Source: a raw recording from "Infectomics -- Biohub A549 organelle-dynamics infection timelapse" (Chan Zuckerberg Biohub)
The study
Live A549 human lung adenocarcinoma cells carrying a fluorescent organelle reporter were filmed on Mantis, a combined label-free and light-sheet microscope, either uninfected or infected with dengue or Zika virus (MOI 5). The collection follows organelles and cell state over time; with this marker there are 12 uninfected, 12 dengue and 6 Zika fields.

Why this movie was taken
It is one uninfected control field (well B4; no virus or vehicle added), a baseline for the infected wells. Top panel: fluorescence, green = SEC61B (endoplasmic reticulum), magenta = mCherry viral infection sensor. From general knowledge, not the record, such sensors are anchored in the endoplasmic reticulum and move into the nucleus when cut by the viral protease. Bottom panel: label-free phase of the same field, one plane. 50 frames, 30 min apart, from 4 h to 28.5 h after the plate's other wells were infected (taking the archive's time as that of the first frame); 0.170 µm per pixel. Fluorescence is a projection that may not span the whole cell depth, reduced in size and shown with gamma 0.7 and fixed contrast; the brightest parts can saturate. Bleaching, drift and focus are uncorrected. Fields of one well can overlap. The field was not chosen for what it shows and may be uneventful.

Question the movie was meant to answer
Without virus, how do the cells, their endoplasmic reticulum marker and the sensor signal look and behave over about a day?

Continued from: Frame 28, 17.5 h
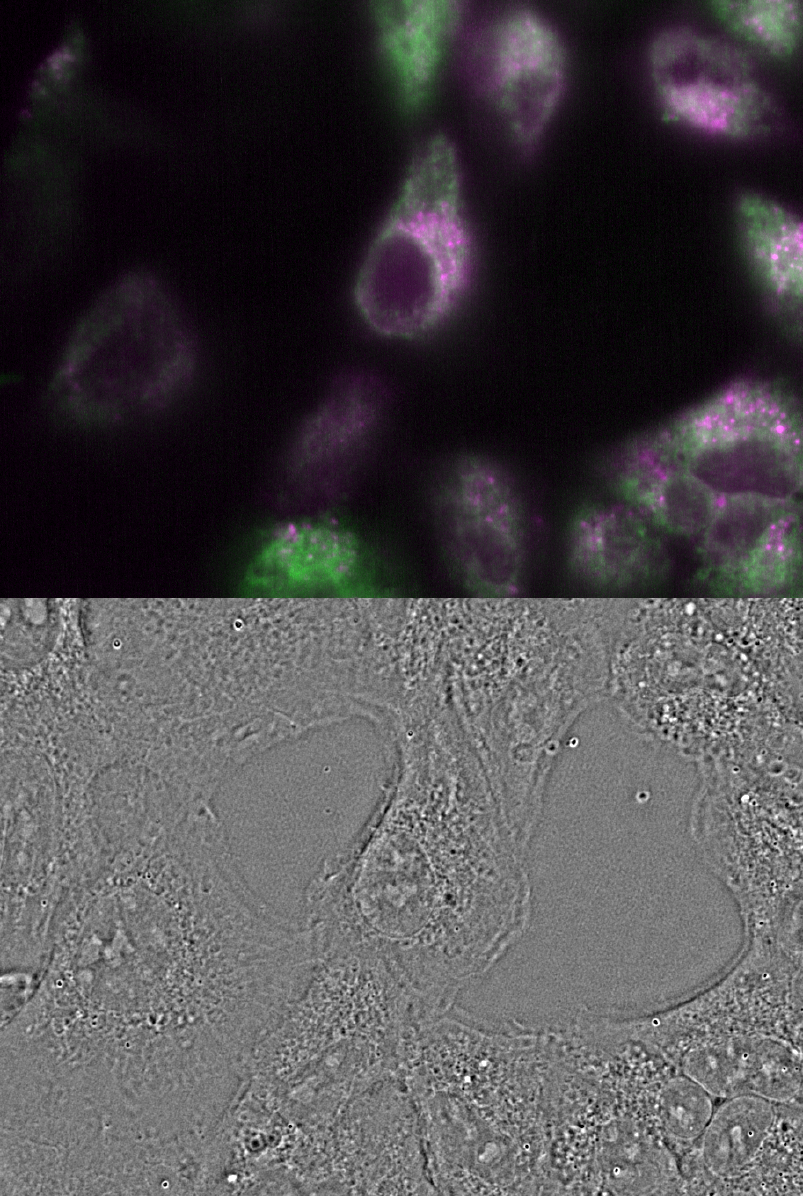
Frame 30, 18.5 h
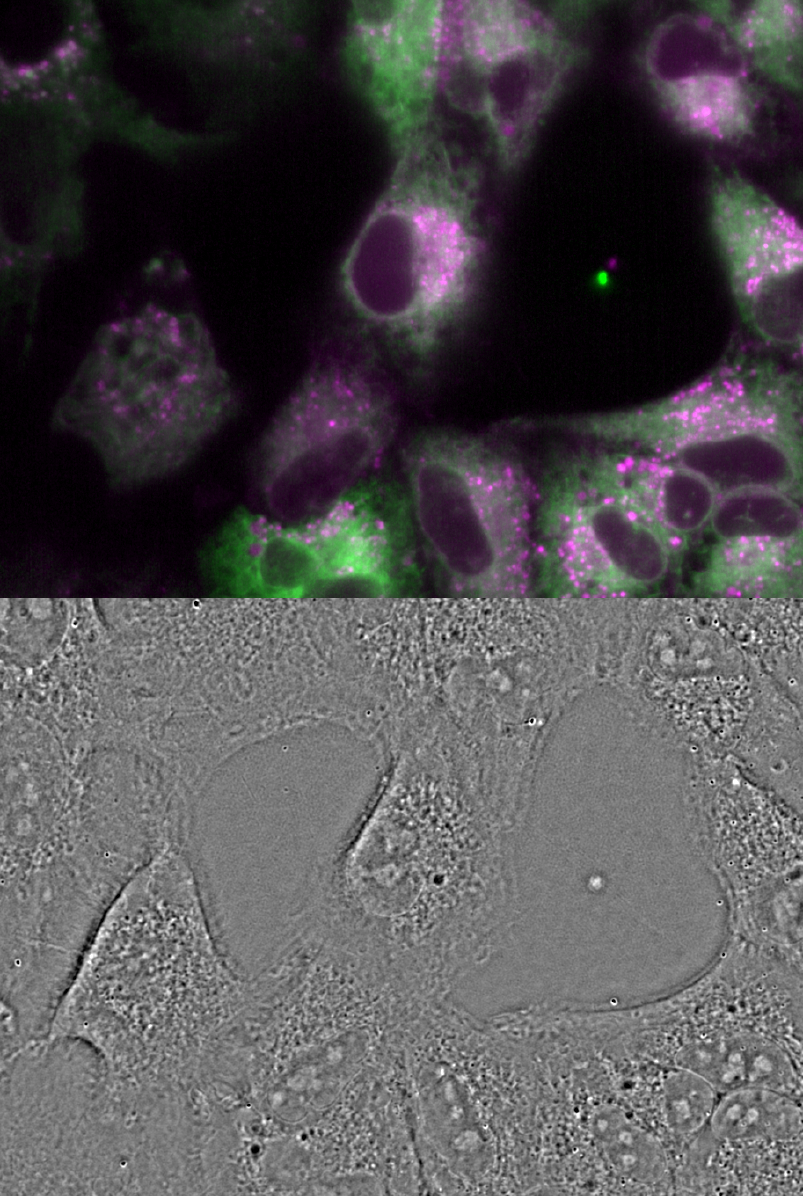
A fourth uninfected cell, at far left, appears to be entering mitosis. At 17.5 h it is spread with a nucleus and nucleoli, and at 18.0 h it is still flat though its nucleoli are less distinct. By 18.5 h it has pulled in to a compact, angular shape with sharp edges, and no nuclear outline remains. Puncta and a SEC61B mesh with dark gaps now occupy its centre, as expected if the nuclear envelope has broken down and ER surrounds condensed chromosomes. Stress-driven retraction is possible until it rounds or divides.

Nuclear envelopes are crisp across the field and flat cells come into view, so the brighter ER is mostly optical. This sharper plane shows even mCherry, with little SEC61B, in most nuclei, still only about half the cytoplasmic level. Relative to SEC61B, mCherry is about two to four times higher in these nuclei than in their cytoplasm, which blurred ER alone would not produce, strengthening the case for a soluble baseline pool. After the tripolar division the upper daughter's nucleus covers about 50 µm², against roughly 65-90 µm² in its two sisters, as unequal chromosome shares would give. Small SEC61B-positive flecks inside these nuclei are probably envelope infoldings.

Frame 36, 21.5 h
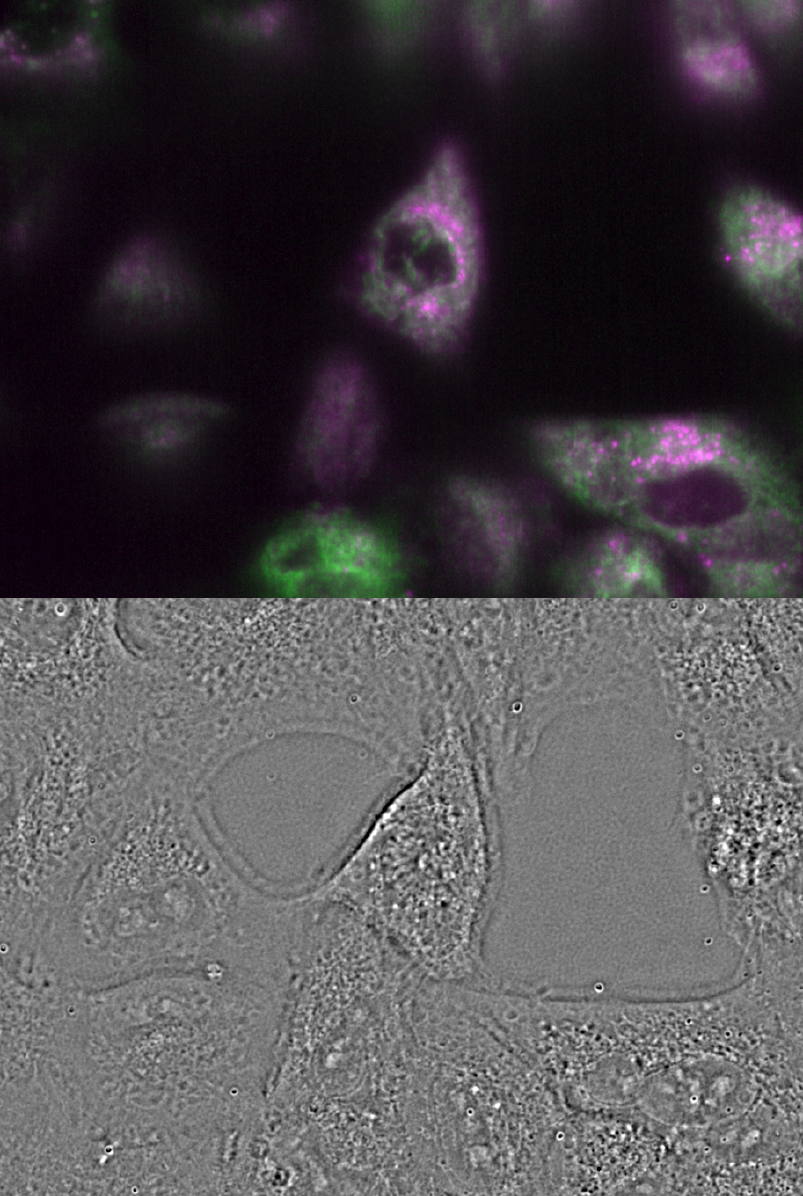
Two more uninfected cells enter or complete division. The far-left cell was indeed mitotic: by 19.0 h two compact, blebbing daughters occupy its place, and by 19.5 h they have flattened and SEC61B outlines their nuclei. Both nuclei first look lobed, the upper one almost double, but by 20.0 h SEC61B encloses one broad upper nucleus, and phase shows it with nucleoli, so the envelope probably smoothed as the nucleus expanded.

The central cell now appears to be in prometaphase. Its nucleus is smooth and intact at 21.0 h; by 21.5 h nucleoli and envelope are gone, the cell has contracted into a taut teardrop, and SEC61B strands cross an irregular dark cavity. ER probably threads between condensed chromosomes, which exclude both reporters and would explain the lost mCherry tint.

The right-edge cell has become compact and coarsely granular, but shows no retraction fibres or chromosome-like dark bar, so nothing here marks it as mitotic. SEC61B and mCherry fade most in the flat cells while phase stays sharp, which fits a focal plane rising above them, not reporter loss.

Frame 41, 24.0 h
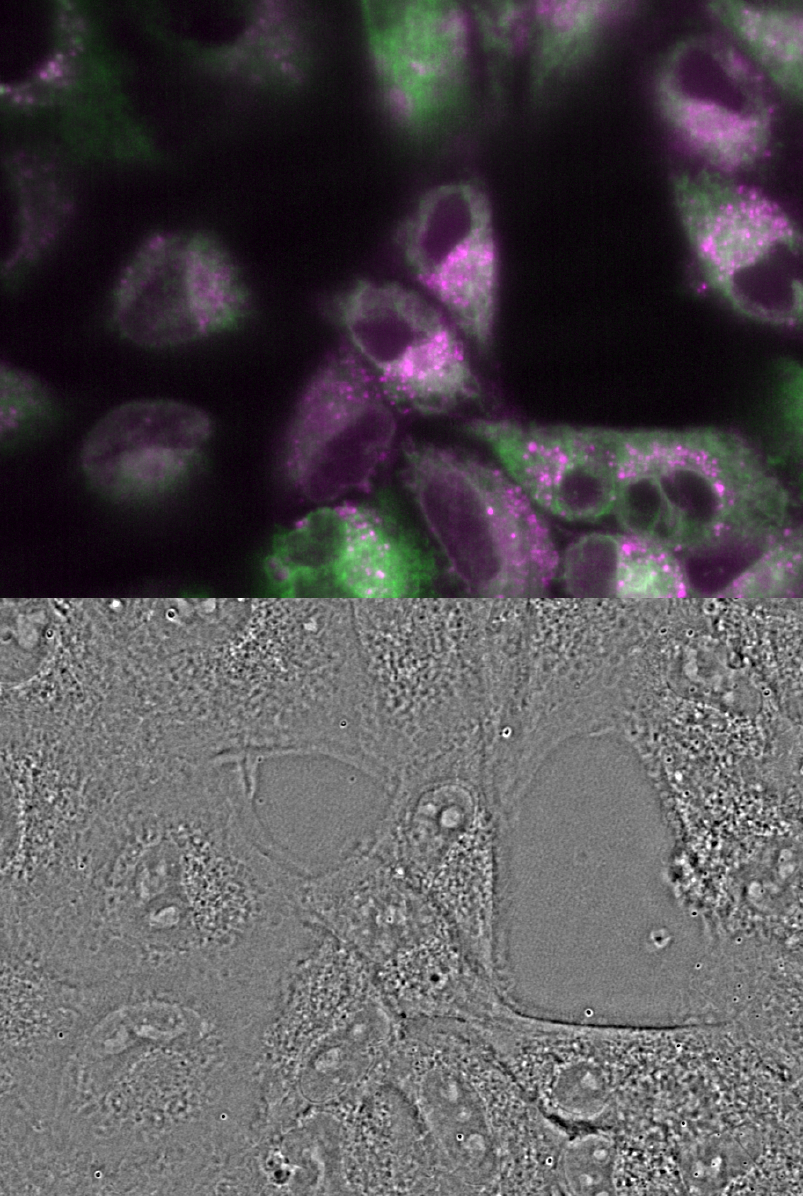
The central cell completes mitosis, confirming the suspected prometaphase. By 22.0 h it is two rounded daughters, each with its main mCherry cluster on the outer, pole-facing side of a dark curve that fits telophase chromosomes, and a few puncta on the inner side. Puncta may be lysosomes collected around the spindle pole. The daughters flatten by 23.0 h and show nuclei with nucleoli; by 24.0 h their puncta form a dense cap on the same side of each nucleus, probably near the centrosome. mCherry is again mainly cytoplasmic. Surrounding lamellae have narrowed both open spaces since 21.5 h, the left from about 370 to 220 µm² and the larger from about 1,290 to 930 µm².

The lower-right cell has a single oval, tinted nucleus through 23.5 h. At 24.0 h, SEC61B membranes divide that site into dark compartments, and phase no longer shows a clear nucleus with nucleoli. Early mitosis is possible, but the cell remains spread, and a lower focal plane could expose deep nuclear folds.

The right-edge cell has not rounded and shows an interphase nucleus. SEC61B and mCherry returning in the flat cells confirms their fading was optical.

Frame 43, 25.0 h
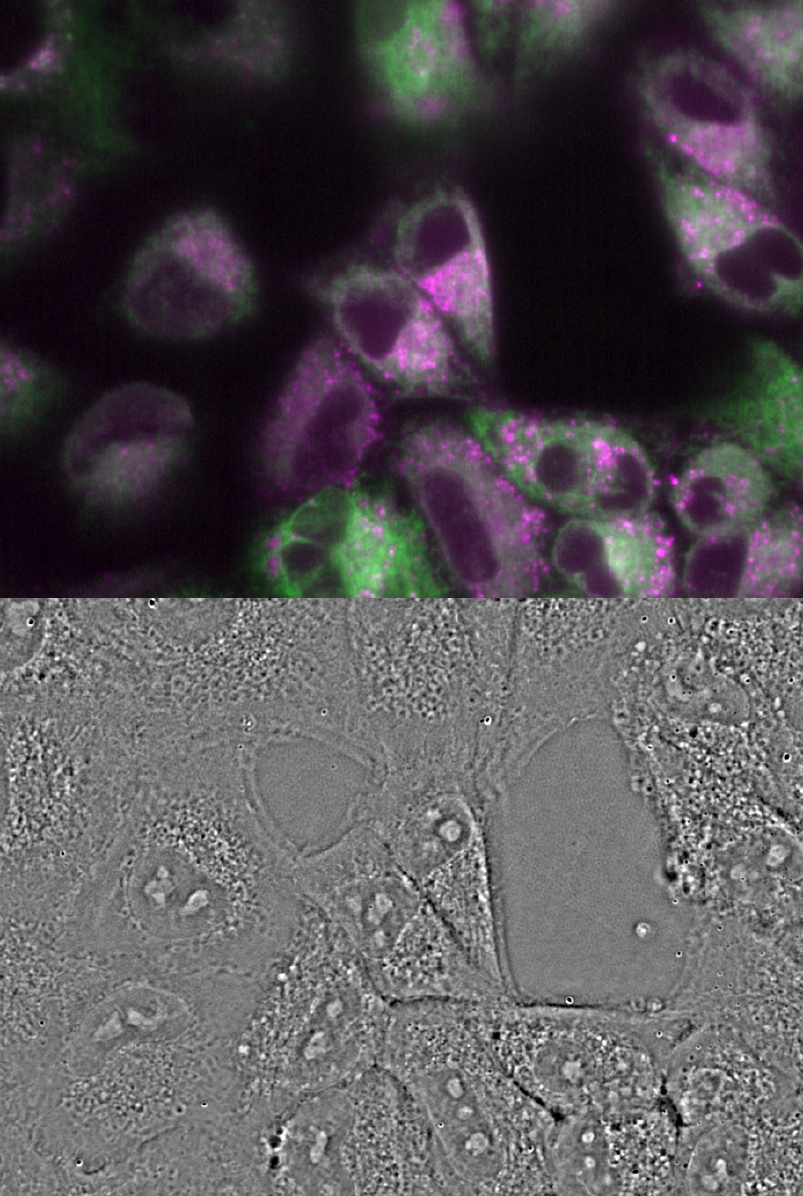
The lower-right cell was in early mitosis at 24.0 h and has now divided. By 24.5 h it has rounded up, and the SEC61B membranes that had partitioned its interior are gone. They surround a single irregular cavity with less than half the mCherry of its own nucleus at 23.5 h or of the nucleus beside it, as expected if condensed chromosomes exclude both reporters. By 25.0 h two small daughters flank a new cleft, each with puncta beside a dark, indented nucleus crossed by SEC61B membrane. The envelopes are probably re-forming around curved chromosome masses.

The left daughter lies so close to its small-nucleus neighbour that the two seem to share one outline. They are probably separate cells pressed together: while the dividing cell was round at 24.5 h, SEC61B dipped in a trough between the two bodies along their upper side, and the neighbour's nucleus stayed intact throughout, whereas mitotic cytoplasm in fused cells usually drives both nuclei into mitosis.

The central cell's daughters keep spreading. Their nuclei have enlarged, a sharp seam separates them, and puncta remain capped beside each nucleus. Nuclear mCherry stays below the cytoplasm across the field.

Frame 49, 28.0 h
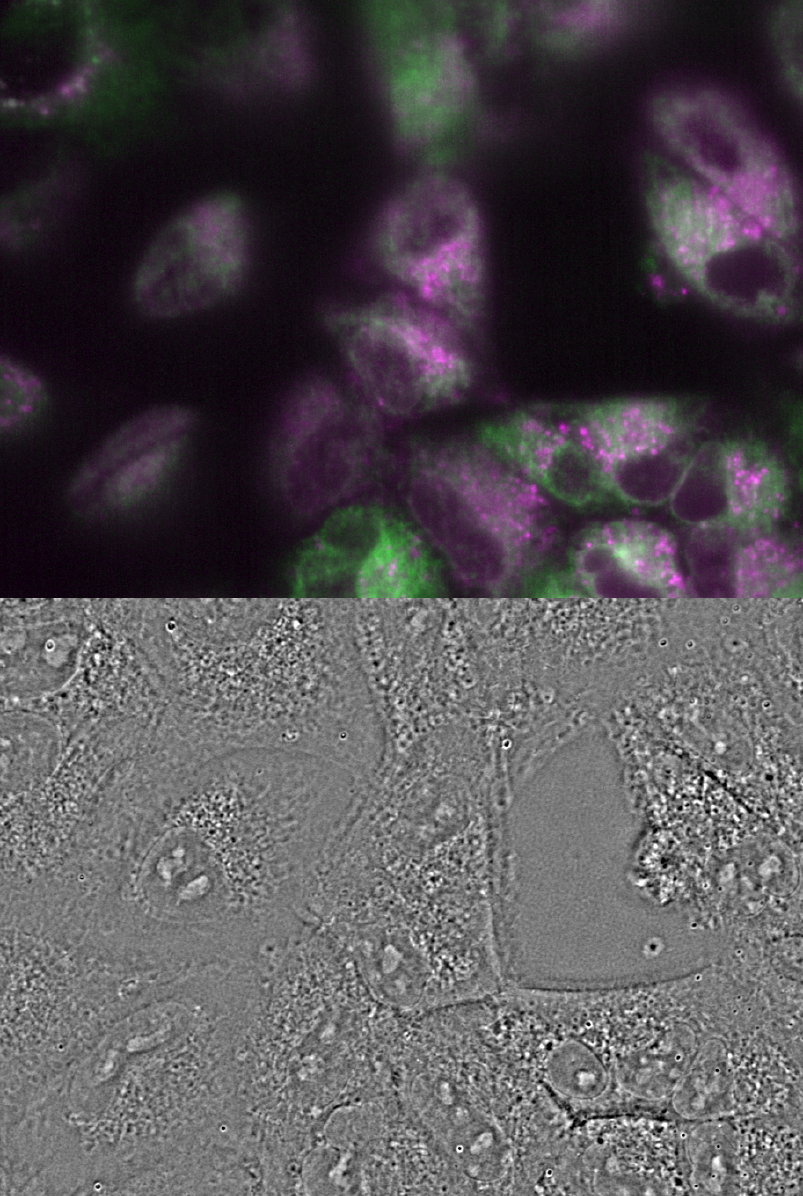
The uninfected cells are closing the sheet and finishing division. The left open space shrinks steadily as thin lamellae, mainly from the cells above and to its left, spread over it; a small hole remains at 27.5 h and is gone by 28.0 h. The larger space also narrows, from about 830 µm² at 25.0 h to 610 µm² at 28.0 h, partly because the right-hand cell pushes a granular lobe with a few mCherry puncta into it.

The newest lower-right daughters regain smooth nuclei by 25.5 h. By 26.5 h the nuclei lie side by side at the shared boundary, with puncta mostly on the outer sides, so their organelles have probably polarised away from the contact.

The left daughter and its small-nucleus neighbour still show no clear seam in phase. Around the small nucleus, however, SEC61B is stronger relative to mCherry than in the daughter's cytoplasm, which favours overlapping cells, since one shared cytoplasm should even this out.

At the lower edge, the SEC61B-bright cell has a nucleus folded into at least two envelope-lined lobes, and the right-hand cell's notched nucleus keeps its SEC61B-lined indentation for hours; both show that irregular nuclei need no virus. Nuclear mCherry stays low throughout; dimming at 28.0 h fits defocus.

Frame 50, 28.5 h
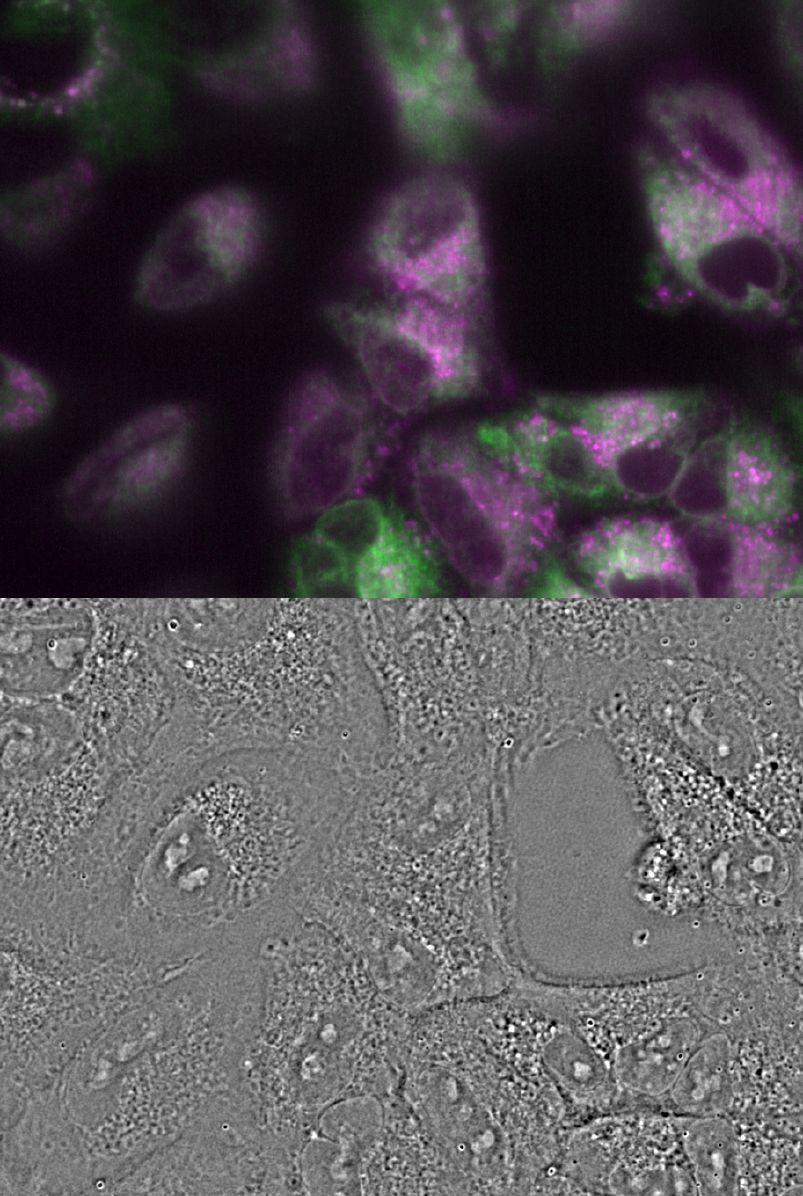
The uninfected sheet has nearly settled: the left space stays closed under thin lamellae, while the larger space, now about 590 µm², is still open and only slightly smaller than half an hour ago. Its lower left corner becomes a rounder arc, as contractile tension along the bordering cells would produce, and the right-hand cell's lobe draws into a compact granular knob with its few mCherry puncta, so this protrusion is not what closes the space now.

Sharper focus shows SEC61B-positive ER filling the notch in that cell's nucleus, supporting a persistent envelope infolding. Around the small nucleus, a SEC61B-rich band lies against the left daughter's puncta-rich cytoplasm. That keeps overlapping cells more likely than fusion, although no clear seam is visible.

Without virus, then, cells blebbed and recovered, migrated and completed six visible divisions, one probably tripolar. The sensor formed bright puncta and lightly tinted interphase nuclei, but remained mainly cytoplasmic. Neither these features nor brief mixing at mitosis can by itself indicate infection; focus changes also prevent dimming from being read as reporter loss.

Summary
SEC61B outlines the ER and nuclear envelope, while the intact sensor should be held on ER membrane until a viral protease cuts it. Without virus, these cells migrated, proliferated and filled space. A blebbing cell recovered by 5.0 h. Six divisions completed (by about 4.5, 13.0, 15.0, 19.0, 22.0 and 25.0 h), one probably tripolar. Dividing cells rounded up on retraction fibres where these were visible, lost their nuclear outline, surrounded presumed chromosomes with ER, then rebuilt SEC61B-lined nuclei and respread. The mCherry puncta, probably lysosomes, passed to daughters and often gathered beside the nucleus, as in the central daughters at 24.0 h. Between divisions, lamellae spread and taut, concave edges formed, probably under actomyosin tension. Sparse cells became a nearly continuous sheet: the left space closed by 28.0 h, while the larger one halved, from about 1,200 µm² at 18.5 h to 590 µm² at 28.5 h. Nuclear mCherry remained below cytoplasmic mCherry in interphase cells wherever focus allowed comparison, at about half its level in the central cell from 5.0 to 21.0 h, without rising.

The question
Partly answered. Behaviour is clear: uninfected cells stay motile and divide, with no visible death in this field (4.0, 12.5, 24.0, 28.5 h). The sensor stays mainly cytoplasmic, with puncta and a faint nuclear tint (12.5, 24.0 h); blebbing, vacuoles, nuclear folds and mixing at mitosis also occur without virus (4.0, 10.0, 12.5, 28.5 h). This baseline lies well below infection: in one dengue field of the same experiment, many nuclei outshine the diffuse cytoplasmic signal by about 13.5 h and more strongly later. The ER keeps its perinuclear and network pattern, but reporter levels differ between cells. Intensity trends are not answered, because defocus (17.5 h), bleaching, saturation and migration confound them. One field cannot give rates or spread between wells, and single infected and uninfected fields do not give the sensor's error rate.

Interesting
1. One rounded cell became three between 14.5 and 15.0 h, probably through a tripolar spindle from extra centrosomes. At 18.5 h one daughter nucleus was clearly smaller than its sisters, about 50 against 65-90 µm². I am fairly confident of three daughters, less so of the mechanism. Labelling centrosomes and chromatin would test it; following the daughters longer, with chromosome counts, would reveal aneuploidy.

2. At 12.5 h, ruffles carry mCherry with almost no SEC61B, and nuclei carry an even tint. Sensor-free cells show neither, so both are mCherry, and nuclei hold two or more times as much mCherry relative to SEC61B as the cytoplasm, which blurred ER alone cannot explain. A soluble or plasma-membrane pool could explain the ruffles, and free mCherry the tint; my confidence is moderate, since light from puncta may add to the tint. Photobleaching recovery, fractionation with blotting, and an uncleavable sensor would test whether free fragments form without virus, raising the sensor's background.

3. mCherry puncta gather beside nuclei and change sides as cells turn or divide. They may be lysosomes that retain mCherry after sensor turnover and follow dynein and the centrosome; moderately likely, since mCherry freed from a fusion in lysosomes stays fluorescent [PMC3931630], but aggregates remain possible. LAMP1 co-labelling, lysosomal inhibition and brief microtubule or dynein disruption would distinguish these.

